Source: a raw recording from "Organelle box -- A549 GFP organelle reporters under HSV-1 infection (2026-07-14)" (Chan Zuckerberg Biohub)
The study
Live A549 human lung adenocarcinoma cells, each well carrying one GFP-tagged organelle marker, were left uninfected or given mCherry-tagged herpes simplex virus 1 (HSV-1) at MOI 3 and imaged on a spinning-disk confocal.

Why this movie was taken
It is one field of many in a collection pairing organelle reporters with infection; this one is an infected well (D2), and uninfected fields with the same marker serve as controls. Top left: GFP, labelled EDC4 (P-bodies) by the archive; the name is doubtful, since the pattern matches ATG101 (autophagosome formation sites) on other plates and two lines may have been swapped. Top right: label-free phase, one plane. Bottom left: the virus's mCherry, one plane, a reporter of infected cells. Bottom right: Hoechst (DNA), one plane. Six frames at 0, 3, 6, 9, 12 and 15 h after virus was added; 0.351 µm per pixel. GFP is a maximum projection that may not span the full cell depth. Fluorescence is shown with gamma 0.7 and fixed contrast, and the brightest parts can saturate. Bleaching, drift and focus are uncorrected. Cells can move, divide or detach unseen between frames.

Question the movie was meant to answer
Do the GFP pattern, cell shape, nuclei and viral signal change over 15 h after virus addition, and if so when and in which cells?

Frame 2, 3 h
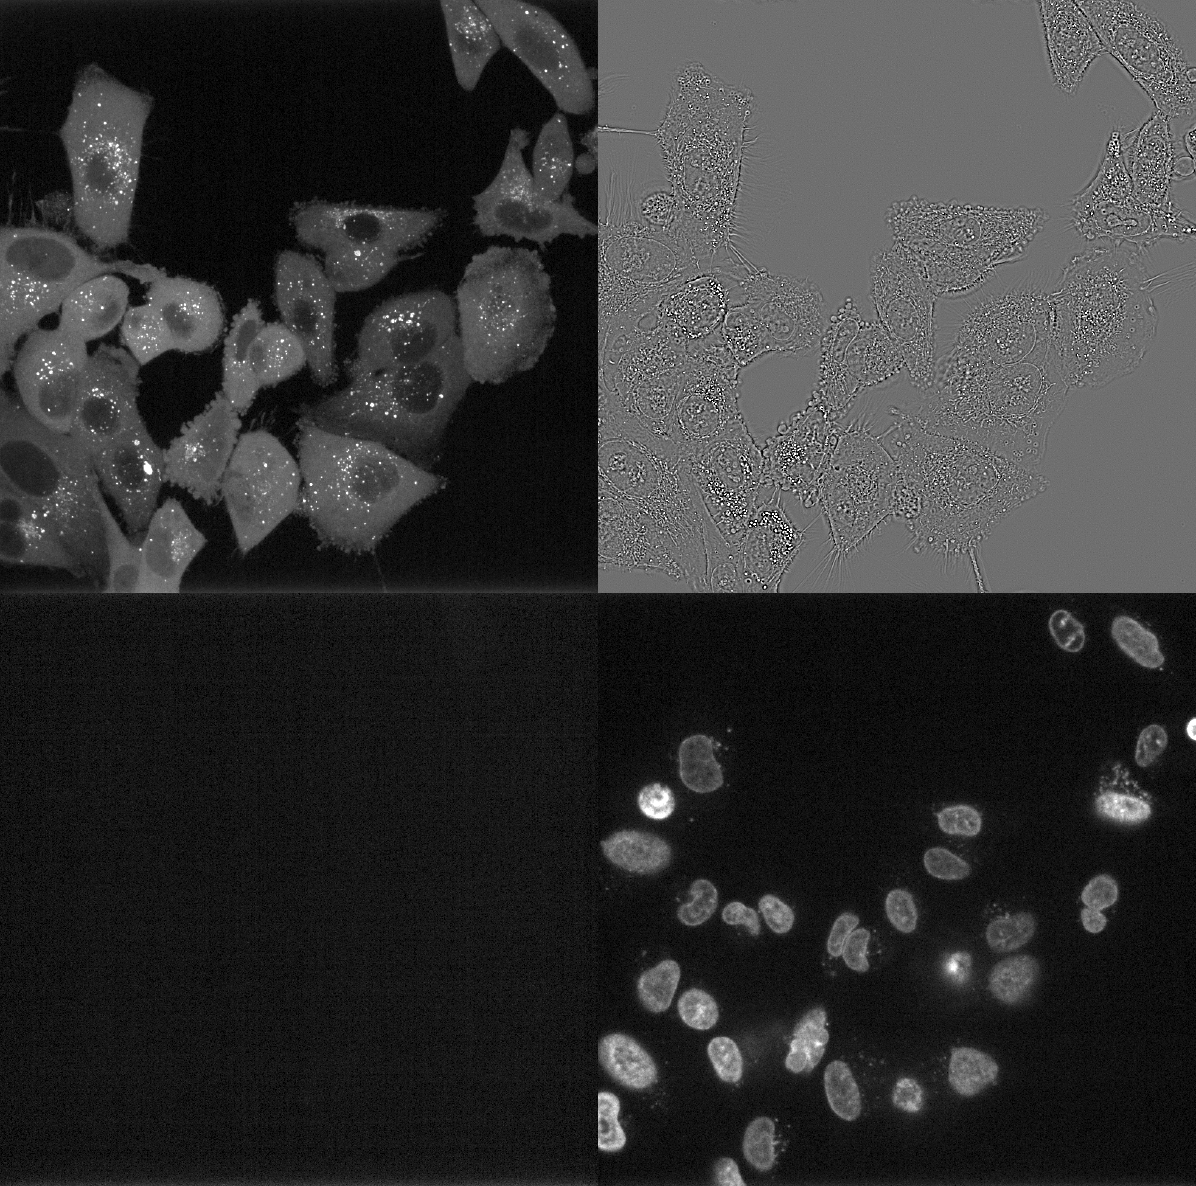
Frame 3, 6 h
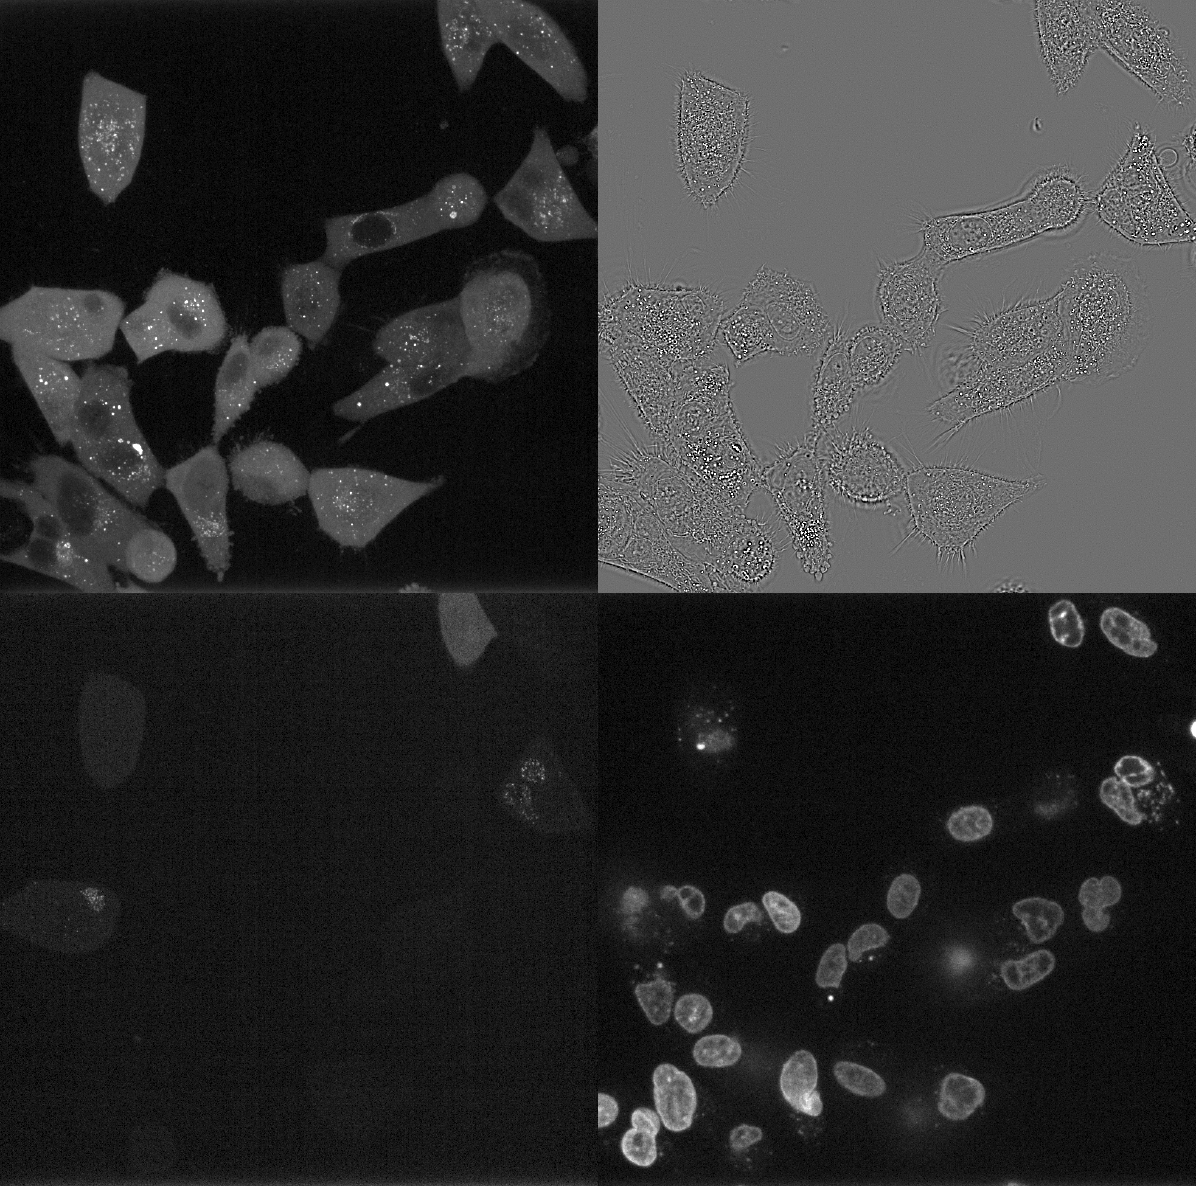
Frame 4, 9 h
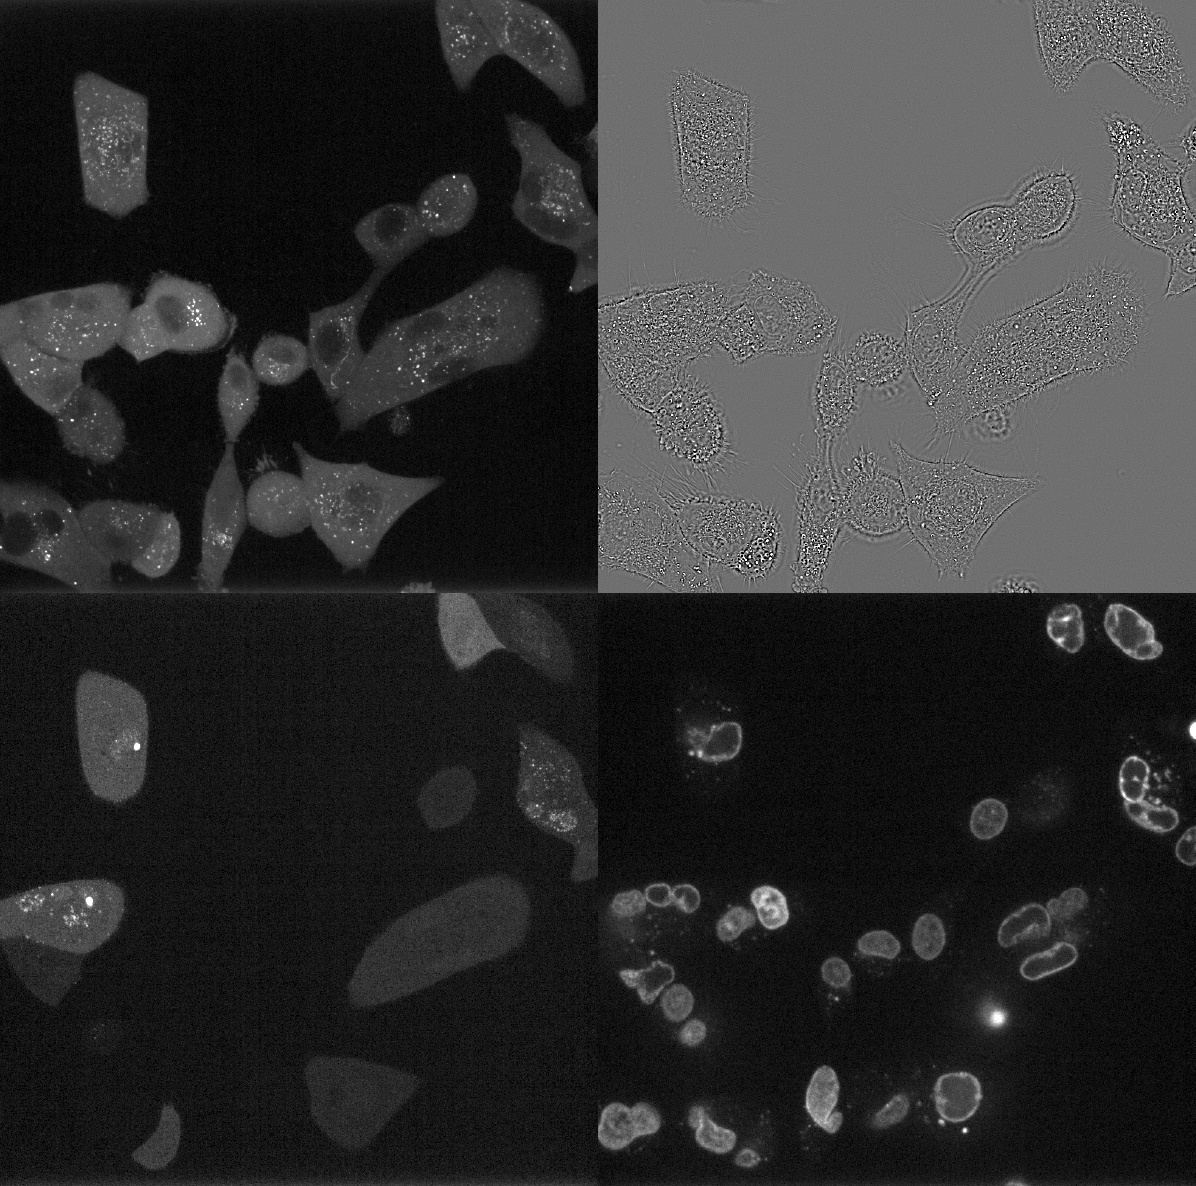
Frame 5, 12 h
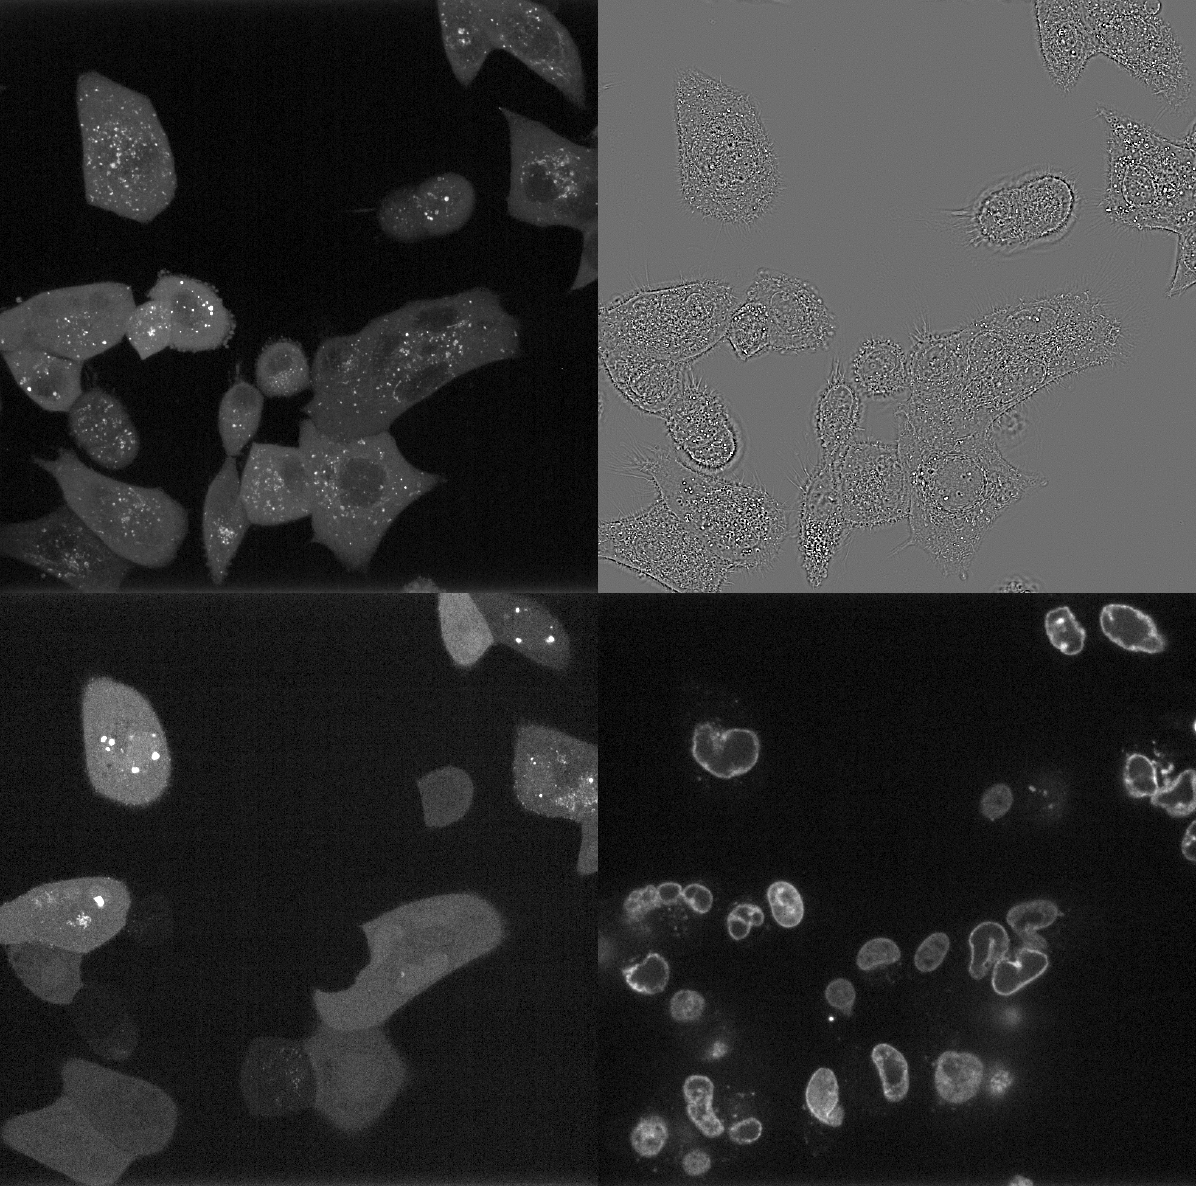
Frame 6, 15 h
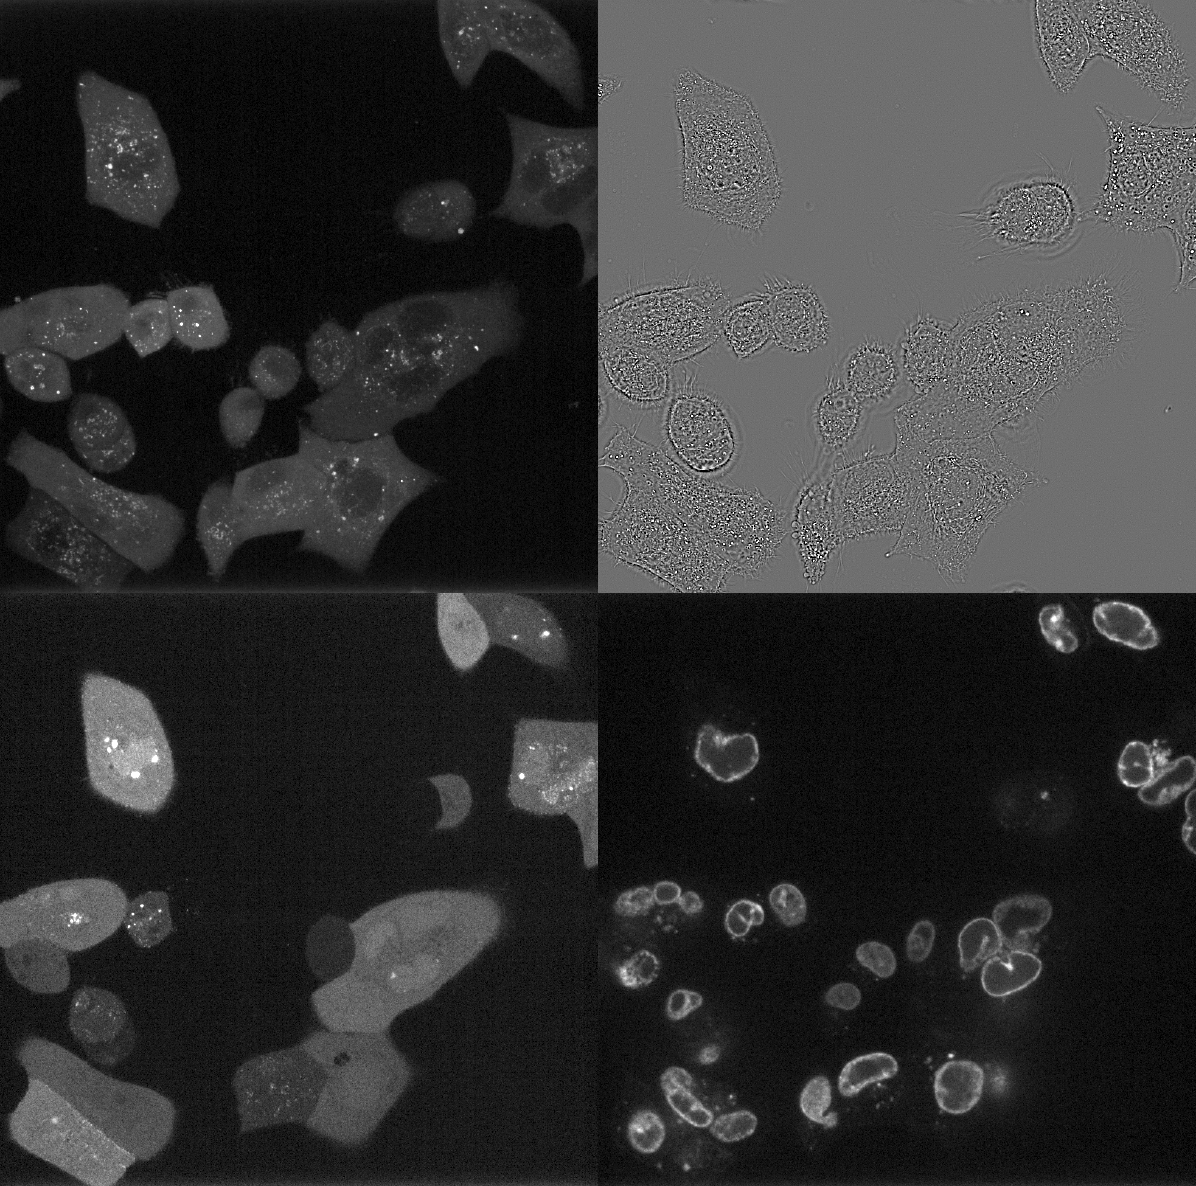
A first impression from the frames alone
A positive and a negative cell become one three-nucleus body, and all its nuclei then swell and become rimmed. Seen: at 6 h the two partners differ in GFP and mCherry; by 9 h one smooth outline has even GFP and even mCherry, and by 12-15 h its nuclei are large with peripheral DNA, including those from the negative side. Established: most wild-type HSV-1 strains fuse cells only sparingly, whereas syncytial mutations in gB, gK, UL20 or UL24 make fusion common. Inference: this stock may be partly syncytial, or A549 may be permissive for fusion. The negative partner's nucleus may have been converted by viral genomes or proteins arriving through shared cytoplasm, which would be a route of spread without free virions.

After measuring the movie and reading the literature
Herpes-infected lung cells fuse with neighbours
Between 6 and 9 hours after herpes virus was added, a lung cell just starting to show the virus's red signal merged with a neighbour that showed none, and in this one event the neighbour's nucleus took on the infected look about three hours after the others.

What cannot be tested comes first. There is no membrane dye, no frame between 6 and 9 h, no immediate-early marker and no genome label, and I did not track whether the acquired nucleus converts sooner than those of unfused cells. Fusion is therefore judged from mixing, borders and nuclei; cause and route of infection are inferences.

In the main movie one pair of A549 cells became one (1 event). At 3 and 6 h a binucleate cell and a GFP-brighter neighbour with one lobed nucleus lie side by side with a phase border. At 6 h part of the binucleate cell has mCherry just above background; the neighbour cannot be told from background. At 9 h one outline holds all three nuclei and its GFP halves differ by less than 1%. mCherry stays even to about 12% through 15 h, while touching unfused cells keep abrupt steps. The GFP maximum projection could blur stacked layers, but mCherry and Hoechst are single planes, so projection alone would not produce this. Summed GFP fell to 0.74, so conservation was not shown.

The resident nuclei are rimmed by 9 h; the acquired one is not (rim/core 0.77) but is at 12 h (1.53). Its swelling is modest, after first shrinking.

Similar merges are likely, less securely, in two of three other infected movies. In C_2_5 a weakly positive cell joins a negative one, but GFP was equal beforehand and some mCherry boxes, near the cell edge, were uneven afterwards. In D_2_14 a GFP-bright and a GFP-dim cell become one, judged by eye. A second C_2_5 pair is probable; C_2_9 is ambiguous. Two uninfected movies show no clear merge and one unclear pair, and multinucleate cells are common there from the start. This suggests virus-driven fusion but is no measured rate. Many touching infected pairs do not fuse.

Whether the stock carries a syncytial variant cannot be told; the record gives no strain. Infection of the neighbour through shared cytoplasm is possible but not supported: at MOI 3 mCherry-negative does not mean uninfected, most negative cells later turn positive, and onset can vary by more than 3 h between cells (PMC5671993, abstract).

HSV-1 fusion is long known, rare for wild-type virus and linked to gB, gK, UL20 and UL24 (PMC5962101, opened); genome delivery by fusion is also in review (PMC8537622, opened). What remains is one well-seen live example with a late-converting nucleus. Frames every few minutes, ICP4 and labelled genomes would decide its cause.

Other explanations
(a) Overlap or one cell hiding over the other: about 5%. The GFP maximum projection could blur layers, but mCherry and Hoechst are single planes and phase shows no border.
(b) Two unfused cells of coincidentally equal brightness: about 3% here. It does happen: a C_2_5 pair is equal in mCherry at 15 h but unequal at 12 and 18 h with borders kept, and a D_2_14 pair is equal at 15 h with a border.
(c) Virus-independent fusion: about 2%; cannot be excluded with two controls, one holding an unclear pair. Multinucleate cells pre-exist in uninfected A549, so multinuclearity alone is no evidence.
(d) Syncytial variant in the stock: cannot tell. Many touching pairs do not fuse (by eye, not counted), against a strongly syncytial culture; rare wild-type fusion, a weak or mixed variant, or A549 permissiveness all fit.
(e) Naive nucleus infected only through the fused cytoplasm: about 10%, untested.

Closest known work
Nearest opened: PMC5962101. Fusion rarely occurs in HSV-1 infection; gB, gK, UL20 and UL24 changes make syncytia; salubrinal makes wild-type virus fuse Vero cells, more at higher MOI, suggesting infected cells prefer infected partners. Same: HSV-1 fusion of adjacent cells into bodies of 3 or more nuclei. Differs: fixed-cell counts with drug or mutants in the passages read. Left as new: one live A549 event with both partners seen before merging, and its late nucleus.
PMC8537622 (opened): review; HSV syncytia often hold no more than 10 nuclei, extent varies by strain, fusion can deliver genomes directly to a new cell.
PMC12499918 (passages opened): syncytial HSV-1 evolves in Vero culture; nuclei in syncytia counted.
PMC9262197 (passages opened): HSV-1 organelle remodelling; the passages shown do not describe cell fusion.
PMC5473834, PMC5378911 (abstracts only): HSV-1 pushes host chromatin to the nuclear edge, explaining rims.
PMC5671993 (abstract only): onset of HSV-1 gene expression can vary by more than 3 h between cells, which can explain the lag.
PMC13556964 (abstract only): review of syncytium-forming HSV-1.

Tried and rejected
Equal mCherry in one frame as a test of fusion: rejected, since C_2_5 and D_2_14 pairs were equal for one frame while keeping borders. C_2_9 top cell and elongated neighbour: similar mCherry at 9-12 h but separate outline and step at 15 h; ambiguous, not counted. Automated nuclear segmentation split or merged touching nuclei, and only about half of mCherry-positive nuclei score as rimmed (for example 11/25 in the main movie at 12 h), while 0-3 per uninfected frame also do. Total GFP conservation inconclusive (0.74). Even mCherry in C_2_5 only partly shown. Control A_2_3: one same-brightness pair loses its visible border, unclear. A keratinocyte giant-cell search was refused at the search limit.

